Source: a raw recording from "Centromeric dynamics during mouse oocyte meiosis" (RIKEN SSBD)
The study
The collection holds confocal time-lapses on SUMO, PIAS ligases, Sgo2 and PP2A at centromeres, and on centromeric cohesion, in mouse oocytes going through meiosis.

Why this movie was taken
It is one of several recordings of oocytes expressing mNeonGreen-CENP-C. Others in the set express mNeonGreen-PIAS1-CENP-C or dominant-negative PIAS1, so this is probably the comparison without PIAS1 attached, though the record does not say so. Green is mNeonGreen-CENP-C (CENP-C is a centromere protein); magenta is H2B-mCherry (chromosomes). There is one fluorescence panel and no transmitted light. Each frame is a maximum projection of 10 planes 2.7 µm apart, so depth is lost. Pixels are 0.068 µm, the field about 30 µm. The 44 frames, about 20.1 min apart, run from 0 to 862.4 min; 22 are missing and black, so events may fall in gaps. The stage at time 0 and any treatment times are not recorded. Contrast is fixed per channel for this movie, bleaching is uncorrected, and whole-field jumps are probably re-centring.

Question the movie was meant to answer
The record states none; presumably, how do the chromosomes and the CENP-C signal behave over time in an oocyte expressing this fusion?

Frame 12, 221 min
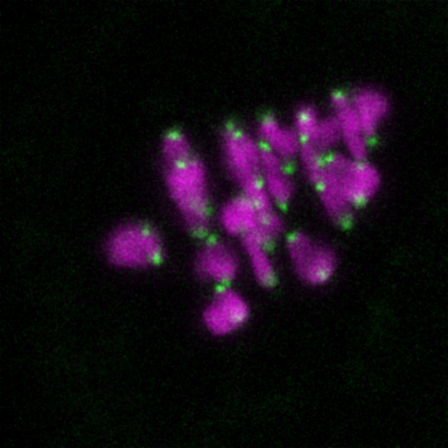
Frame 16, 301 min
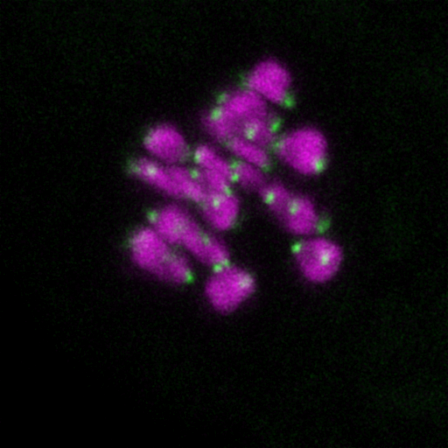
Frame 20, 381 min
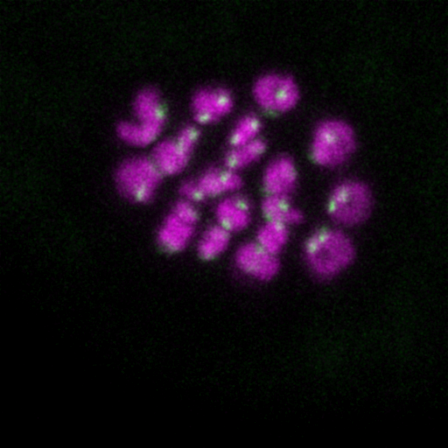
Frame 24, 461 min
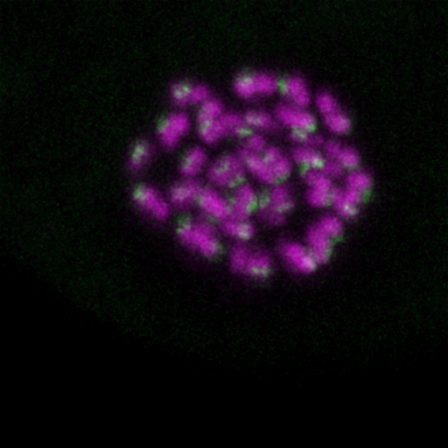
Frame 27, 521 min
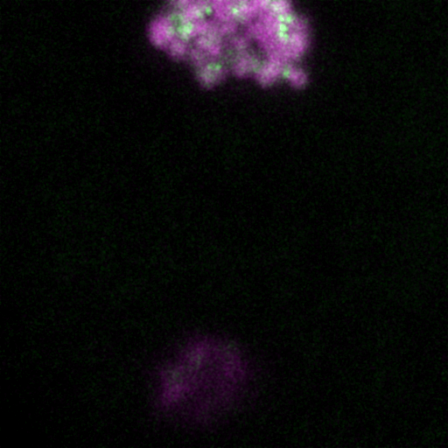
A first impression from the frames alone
Sister centromeres resolve into tight pairs as soon as homologues come apart. At 381 min most centromeres show as single spots. At 461 min about 70 smaller, dimmer spots sit mainly in pairs 0.5-0.6 µm apart on slimmer bodies, before the two sets are visibly far apart. The fall in spot brightness is a step, as expected when one fused signal becomes two. Published mouse oocyte work describes separase-dependent individualisation of sister kinetochores around anaphase I; this movie may catch it live at homologue disjunction rather than later, in meiosis II. It would separate loss of side-by-side kinetochore fusion from loss of centromeric cohesion, because close pairs persist for hours afterwards.

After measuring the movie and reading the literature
Sister centromeres look double by anaphase I
In two of two filmed mouse egg cells that divided, centromeres that mostly looked like single dots before matching chromosomes separated more often looked like close twin dots in the usable images afterwards, a known step that these movies cannot time precisely.

In meiosis I two sister centromeres act as one unit; before meiosis II they must become two. The first reader saw CENP-C dots become tight pairs between 381 and 461 min. First, what could not be tested: the 3D distances and the intervening images needed for 'as soon as homologues come apart' do not exist here, and nothing here perturbs separase or cohesin.

Doublets among in-focus centromeres are 4/30 at 381 min and 15/32 at 461 min, spacing 0.54 µm. L16 goes from 10/153 in metaphase to 10/24 after division. That is 2 of 2 dividing oocytes; two that show no anaphase in the frames viewed stay low.

Could the raw-data processing make this? The files are maximum projections of planes 2.7 µm apart, smoothed and contrast-scaled. Projection can overlay different chromosomes and does make some pairs. Dimming plus noise gives 32/170 in this oocyte and 45/231 in near pole-on metaphase L20; haze plus noise gives 13/83 in L16. None reaches the observed level, but they show that perhaps a third of the doublets may be spurious. View is not excluded, because L20's tilt was judged by eye.

Several measurements speak against the first reading. Fewer than half the centromeres are doublets, so 'mainly in pairs' fails, and 70 spots was not reproduced. Metaphase or prometaphase frames reach 7/26 and 5/20. Later frames total only 71/238, so 'pairs persist for hours' is not shown. Artificial splits are found in 0/20 at 0.30 µm, 2/22 at 0.45 and 9/20 at 0.55, while published metaphase spacing is 0.39 µm (PMC8629431). 'Single' may therefore mean unresolved, and the change a modest increase across the limit.

The dimming needs no loss of CENP-C: peaks fall from 115 to 65, but summed centromere signal falls only 4% and total green rises.

The biology is known. PMC12436617 states that separase-dependent kinetochore individualisation occurs in anaphase I, citing Gryaznova 2021 (what I take to be that paper was unavailable). Ogushi places the split in late telophase I and already separated fusion from pericentromeric cohesion. What is left as new is timing: at 461 min chromatin is not compacted and lacks the later diffuse green. That is one frame in one oocyte. The source paper was not found and its record has no text.

Verdict: doublets become commoner in 2 of 2 dividing oocytes, best read as known sister individualisation at anaphase I (about 60%); cause and exact time untested.

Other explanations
1) Viewing angle: sisters lie side by side across the spindle, so a pole-on view shows them best, and 3D-SIM distinguishes them from the pole in metaphase I (PMC8629431). Frame 24 and L16 frame 34 both look pole-on. Against: near pole-on L20 frames, dimmed to match, give 45/231 against 15/32; L16 frame 35, a different view, gives 4/11 (small). L20's tilt was judged by eye, so this is not excluded; about 20-25% as the main cause. 2) Different chromosomes overlapping in projection: two sets of dyads overlie each other at frame 24 and L16 frame 34 is crowded; it surely makes some pairs. The 39 coarse centromeres leave little room for it to make most; about 10%. 3) Noise or defocus: nulls reach about 17-19%, so roughly a third of the observed doublets could be of this kind, not all; about 5%. In L16, adding haze and noise to frame 32 gives 13/83 against 10/24. 4) CENP-C loss or bleaching for the dimming: summed signal falls only 4% from frame 20 to 24, so it is not needed there; diffuse signal limits this test.

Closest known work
NEAREST OPENED: PMC12436617 (EMBO J 2025, passages read) states that separase-dependent sister kinetochore individualisation takes place in anaphase I, and already in late anaphase I, citing Gryaznova 2021. Same event, same organism; differs in not being this live projection. PMC8629431 (Ogushi 2021, passages read): mouse oocytes, centromeric REC8 cleaved after anaphase I, 'late telophase I' cleavage splits sister kinetochores; sisters 0.39 µm apart in metaphase I controls and 0.71 µm after forced centromeric cleavage; already separates fusion from pericentromeric cohesion. Differs: fixed samples for spacing and a later stated time. PMC8013787 (passages read): meiosis II deprotection; cites Gryaznova, nothing like this seen in the passages. PMC8013791, which I take to be Gryaznova 2021 itself, is not in the open collection, not read. LEFT AS NEW: at most the earlier stage of one frame in one oocyte.

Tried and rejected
Simple peak counting with nearest neighbours was rejected: 172 peaks at frame 24 and many 'pairs' in metaphase too, because the threshold follows brightness. Chromosome-body counts were rejected: they give 35-47 bodies in main metaphase frames 16 and 20, where 20 bivalents are expected, so 'slimmer bodies' rests on looking. A first version crashed. The nearest-neighbour tilt measure did not discriminate. L21 was not measured. L16 frame 32 alone against 34-35 is weak (3/28 against 10/24, p=0.02).

